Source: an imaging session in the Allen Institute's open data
# When the eye moves, an old picture is new again to visual cortex

About two seconds after this mouse earned a drop of water, its visual cortex often responded as though the picture on the screen had changed a second time. The picture was the same. The mouse had finished drinking and flicked its eye sideways by a few degrees, and the excitatory cells of primary visual cortex answered as strongly as they did to a real change. The memory that lets these cells tell new from old seems to be tied to where the picture falls on the retina, although the eye movement itself probably adds to the response.

## The circuit and the task

Primary visual cortex (V1) receives the eye's signals through the thalamus and passes them to higher areas, including the neighbouring lateromedial area (LM). Excitatory cells in both areas adapt: they respond less when a stimulus repeats. Earlier work on the task used here proposed that adaptation can itself serve as a short-term memory, since anything that evokes a large response is probably new (Hu and colleagues, 2021).

The Allen Institute imaged 658 excitatory cells at once in one adult male mouse, 450 in V1 and 208 in LM. The mouse was head-fixed but free to run. The cells lay at four depths from 73 to 300 µm and carried the calcium indicator GCaMP6f. For an hour, one of eight natural pictures flashed for a quarter of a second every 0.75 s. Now and then the picture changed, and licking at a change earned water. A few flashes were left out, and the screen was blank for five minutes before and after the task. This was the mouse's third session with these pictures, so they were no longer new but still fairly recent.

For 48 minutes the mouse worked well, reporting 156 of 169 changes (92%) with a median delay of 0.40 s. It kept to a strict routine. It ran at about 34 cm/s, came to a halt 0.3 s after a change, licked until 1.8 s, and was running again at 2.3 s. Results come from this working period unless stated otherwise.

Response sizes below are multiples of the response to an ordinary repeat, meaning the seventh or a later flash of the same picture while the mouse ran. They measure calcium events, with each cell scaled so that the brightest do not dominate. On this scale a change evoked 2.7 in V1 and 3.2 in LM, and reached half its height in about 0.1 s. Activity was sparse: 2.2% of V1 cells had a detectable event on a repeat and 4.5% on a change. When the pictures first appeared, 36% of all cells distinguished among them in their events, and 47% in plain fluorescence. That much is standard for this task.

## A second wave follows the drink

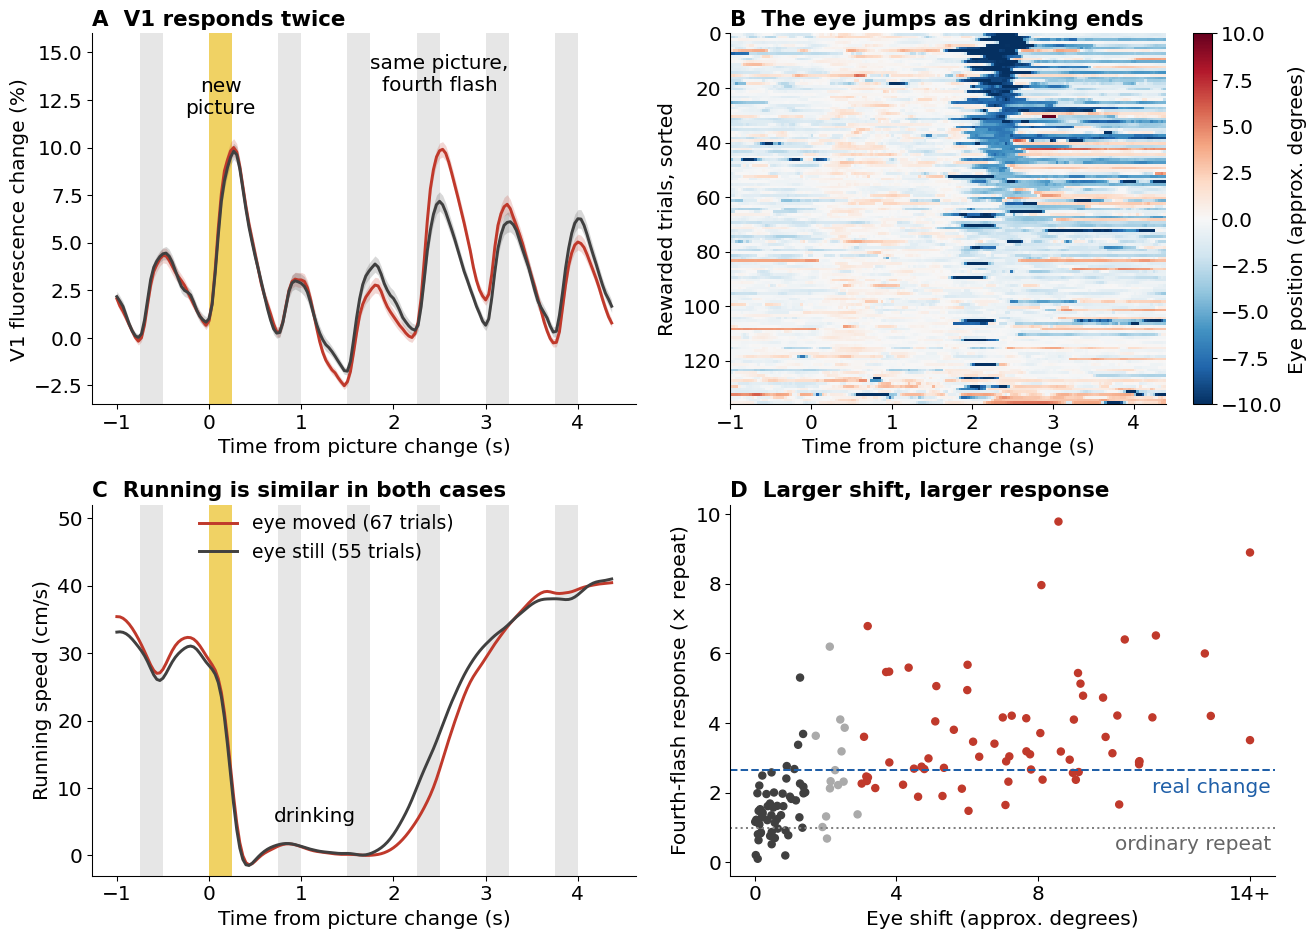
Simple adaptation predicts a large first response followed by a steady decline. After a rewarded change, V1 did something else. Its response dropped to 0.6 on the second and third flashes, while the mouse stood and drank. On the fourth flash it leapt to 2.8, as large as the response to the change itself. LM also rebounded, to 2.7. The second wave was absent on the 11 trials in which the fourth flash happened to be left out, though only three of these had the eye shift described below. After the 13 changes that the working mouse missed, V1 showed neither a dip nor a clear rebound (1.2, then 1.3).

The obvious explanation is the return to running, which is known to amplify visual responses. But the eye accounted for more. On 67 of 136 rewarded trials it was displaced by more than about 3° at the fourth flash, typically by 7° and almost always in the same direction. It usually swung at least halfway back within a second. Only 6% of ordinary repeats came with such a shift. These angles are estimates from an uncalibrated eye video.

With the eye displaced (red in the figure), V1's fourth-flash response was 3.8, with a 95% interval of 3.4 to 4.2. On the 55 trials with the eye still (black), it was 1.6. Trial by trial, the response followed the shift with a rank correlation of 0.73, or 0.65 after allowing for running, pupil size, brain motion, picture and time in the session. Whether the eye had moved mattered more than how far, since among the shifted trials the correlation was only 0.24. The mouse actually ran a little more slowly on the eye-shift trials. Plain fluorescence gave the same pattern on a smaller scale: 2.2 with a shift, 1.5 without, and 2.0 for a real change.

The shift also altered which cells responded. With the eye still, the pattern across V1 cells closely matched the pattern that the same picture evoked as a change, with a correlation of 0.88 after allowing for noise. With the eye displaced, the match fell to about 0.4, although the cells with the largest signals mostly kept their pattern.

The second wave therefore seems to have two parts. A modest part reactivates the same cells, and may reflect renewed running or recovery during the quiet drinking period. A larger part brings in other cells, probably because the shifted picture now drives inputs that the preceding flashes had left unadapted. Why the eye jumps at that moment is unknown. Head-fixed mice make such movements when they try to turn their heads (Zahler and colleagues, 2021), so one guess is that the mouse is turning away from the spout.

## A step of four degrees is enough

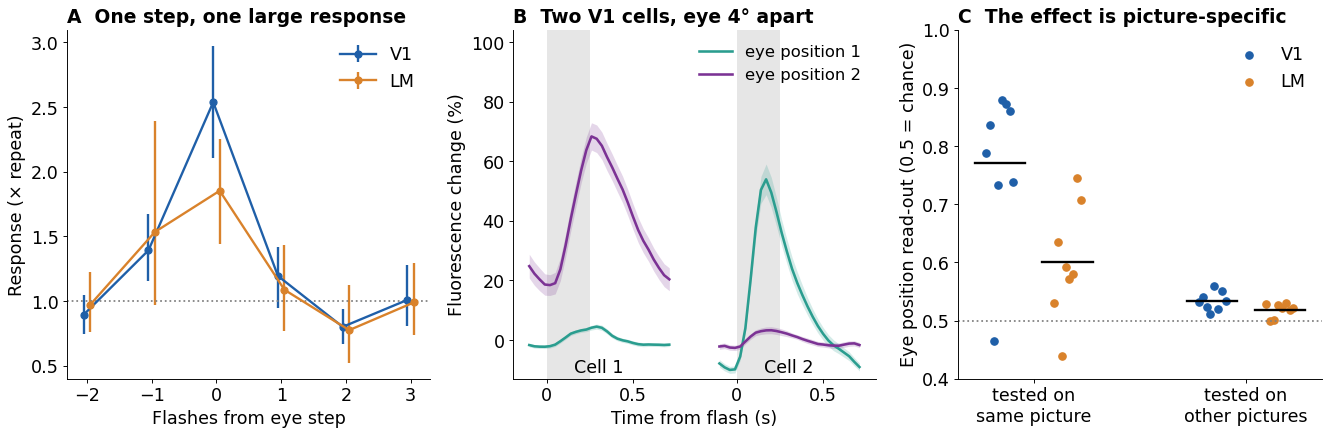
If that account is right, an eye movement should renew the response without any reward. The eye made 31 clean steps during long runs of repeats, with a median size of 4.4°. V1 answered the next flash with 2.5, close to its response to a real change. One flash later it was down to 1.2, although the eye stayed in its new position. LM reached about 1.9, not clearly above its 1.5 on the flash before. The V1 effect held for the 24 steps made in the grey gap between flashes (2.6), so it did not require the picture to sweep across the retina. It also held for the 12 steps during which the mouse kept running (2.8), whereas a return to running without an eye step gave only 1.1.

Between steps, the eye tended to rest in one of two positions about 4° apart. Total V1 activity was the same in both (0.93 and 0.96), so neither position simply gave a better view. Individual cells, however, could be very particular. Among 88 V1 cells active enough to test, 14 responded differently to their preferred picture in the two positions, 13 of them by more than twofold. Five favoured one position and nine the other. The figure shows two of the clearest, each nearly silent in one position.

The V1 population revealed where the eye was resting. On a scale where 0.5 is chance and 1 is perfect, 208 V1 cells scored 0.77 on held-out flashes, and seven of the eight pictures supported the read-out. A read-out learned on one picture failed on the others (0.53). This is what one expects if the eye moves different edges and patches into each cell's receptive field, the part of the scene it sees. A general eye-position signal should have carried over between pictures. The same number of LM cells scored only 0.60. That fits LM's larger receptive fields, known from other work, though its visual signals here were also somewhat weaker.

Not everything fits a purely retinal account. Activity was already somewhat raised on the flash before a step (1.4). And V1 responded to eye movements with no picture at all: on the blank screen before and after the task, 64 movements of about 7° raised its activity from 0.55 to 1.7. V1 is known to receive a non-visual signal from the thalamus during rapid eye movements (Miura and Scanziani, 2022). That signal, a brief burst of arousal or the shifting edges of the screen could be responsible. Such a response is unlikely to explain the whole second wave, however. The extra activity after drinking peaked with the flash whether the eye had moved early or late, and only about a tenth of its pattern across cells was shared between pictures.

## A few cells keep reporting a repeated picture

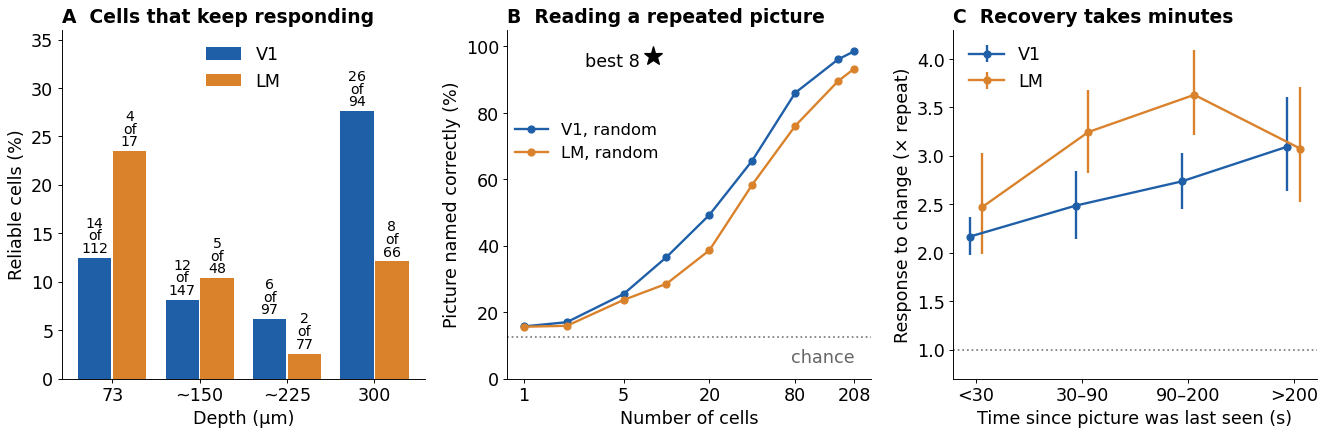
Most cells responded only rarely once a picture had been repeating for several seconds. A minority kept going: 77 cells (12%) had an event on more than a quarter of the repeats of their preferred picture. These reliable cells produced half of all events during repeats, and over a third of those during changes. They also adapted somewhat less. On separate trials, their response to a change was about 2.5 times their response to a repeat, against about 3.2 times for the other cells.

Reliable cells were most common in the deepest V1 plane. They made up 28% of cells at 300 µm, against 9% in the three planes above. LM showed no clear enrichment at that depth (12% against 8%).

This unevenness sets how many cells are needed to name a picture from a single repeat, where chance is 12.5%. Read from their fluorescence, twenty randomly chosen V1 cells were right on 49% of held-out flashes, 80 cells on 86%, and 160 cells on 96%. LM cells did a little worse, reaching 76% with 80 cells. Forty cells from the deepest V1 plane scored 89%, against 41 to 65% for forty from a shallower V1 plane. Just eight well-chosen cells, one for each picture, scored 97%.

Fluorescence may flatter the quieter cells, because the mesh of axons and dendrites around them also identified the picture almost perfectly. From events alone, 80 random V1 cells scored 69%. The reliable cells together still scored 99%, and all the other cells together 75%.

A depth of 300 µm is near the top of layer 4, where thalamic input arrives, so one guess is that stronger input keeps these cells responding. The deepest V1 plane did not escape adaptation, though. Its response to a change was 2.4 times its response to a repeat, against 2.8 in the planes above. Its cells also had larger outlines and about twice as many events even on a blank screen. With a single field of view at each depth, optics and cell sampling may contribute.

## The trace of a picture lasts for minutes

Adaptation was fast, with most of the drop complete by the second flash, even after missed changes when the mouse was not drinking. Recovery was slow. When a picture returned within 30 s of its last appearance, V1 responded with 2.2. After 30 to 90 s the response was 2.5, after 90 to 200 s it was 2.7, and after longer absences it was 3.1. Other pictures filled all of these intervals, so the trace was specific to the picture and survived competing input.

The relation was modest from trial to trial (rank correlation 0.32), but it held after allowing for the preceding picture, running, pupil size and time in the session (p = 0.001). In plain fluorescence, only the deficit in the first 30 s was clear. LM showed a similar early deficit and a less consistent trend afterwards.

The immediately preceding picture left a briefer mark. It slightly altered which cells responded to a change (p = 0.006), and this influence was undetectable one flash later. Lingering calcium from the earlier picture could explain some of it.

None of this built up into a decline over the hour. Across five successive stretches of the working period, V1's response to repeats stayed between 0.9 and 1.1, and its response to changes between 2.4 and 2.9. The circuit thus seems to combine a fast process, perhaps depression of recently used synapses, with a slower one that tracks how recently each picture was seen. Other work has found that V1 responses scale with how rare a stimulus is (Tring and colleagues, 2023). A slowly fading trace would be one way to achieve that.

## A large response need not make the mouse lick

Both areas signalled a change before the typical lick, though the mouse was already braking by then. A read-out of the first 0.28 s of activity, set to mistake 5% of repeats for changes, caught 85% of the changes that the mouse reported, from either area. Eye movements fooled this read-out. From V1 it labelled 61% of the eye-shifted fourth flashes as changes, and from LM 30%.

The mouse began licking on just one of those 67 flashes. It had only just drunk, and the task never changes the picture so soon, so it may simply ignore that moment. Eye steps at other times were followed by licks on 5 of 20 occasions, against 10% of flashes with a still eye. That hints at occasional confusion, but the sample is small.

A missing flash misled the mouse far more. It licked on none of 65 omissions that came while it was waiting for a change. It then licked at 58% of the flashes that followed an omission, against 11% of other repeats. Earlier work attributed such errors to recovery from adaptation during the longer gap (Hu and colleagues, 2021). Recovery did occur here, but it reached only 1.3 in V1 and 1.7 in LM, and in V1 fluorescence it was about equal to the effect of an eye step. Only 2 of the 658 cells increased their activity during the gap itself. The size of V1's response alone therefore does not explain which events drew a lick.

Response size was not irrelevant, since the 13 missed changes evoked less than reported ones in both V1 (2.0 against 2.7) and LM (1.5 against 3.4). But ordinary false alarms were not preceded by a false change signal in V1, which responded with 0.8 on those flashes. LM was more active (1.5). The mouse began braking within about 0.15 s of a flash, so these differences may partly reflect the movement. Neither area predicted a false alarm well from its early activity, scoring about 0.6 where 0.5 is chance. Running speed just before the flash scored 0.79, because the mouse was already slowing down. One reading is that circuits beyond these two areas weigh the visual signal against timing and the animal's readiness to respond.

## When the mouse rests, the reliable cells fade

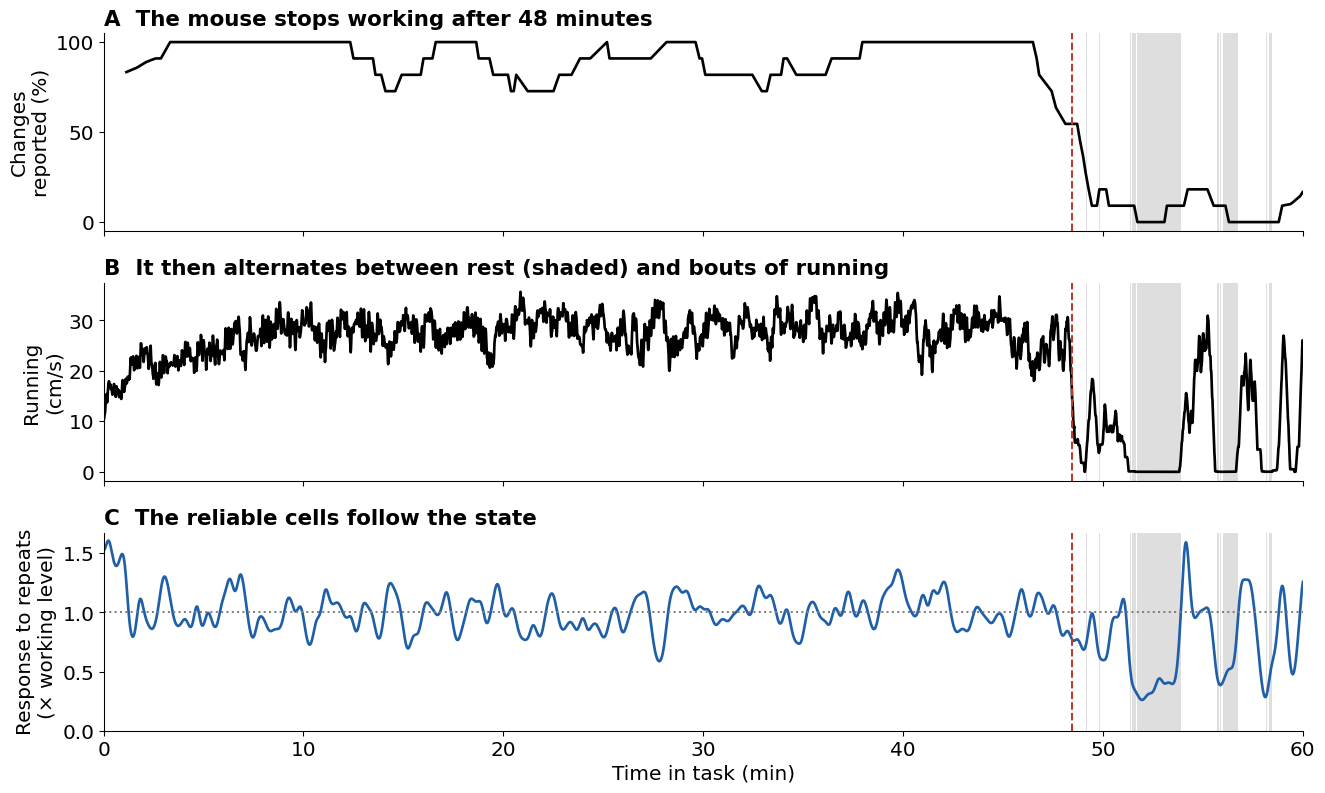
After 48 minutes and about 1.1 ml of water, the mouse stopped working. It reported only 5 of the remaining 64 changes, and alternated between bouts of running and rest. During about four minutes of rest its pupil was 27% narrower than during work.

In rest, the reliable cells' responses to repeats fell to 0.4 of their working level. The fall was the same when the eye was in its usual position. The other cells lost none of their sparse events, although their fluorescence responses may have weakened. A V1 read-out that had named repeated pictures almost perfectly during work was now right only 60% of the time. Changes still got through: their response was smaller, at 1.5, but the new picture was named correctly on 21 of 23 occasions.

Fading of the indicator cannot explain the loss, because each long bout of running reversed it. On the flashes during which the mouse was actually running, the reliable cells responded at 1.6, and picture read-out was again almost perfect. Performance did not recover to match. The mouse reported only 4 of the 13 changes that came while it was running, and the nine it ignored evoked a large V1 response of 3.5. But V1's response to repeats had also risen in these bouts, to about 1.9, so a change stood out less than it had during work.

Sustained reporting of a repeated picture therefore went with running and arousal, which this session cannot separate, and did not require the mouse to be working. A likely mechanism is the known rise in cortical gain in active animals. The mouse probably quit because it had drunk enough. Whenever it ran, its visual cortex still identified the picture and marked changes, if less distinctly.

All of this comes from one session in one mouse, whose habit of moving its eye after drinking may be its own. The eye was observed and never controlled. Shifting the picture by 4° while the eye is still would test the central idea, and should renew V1's response for about one flash.

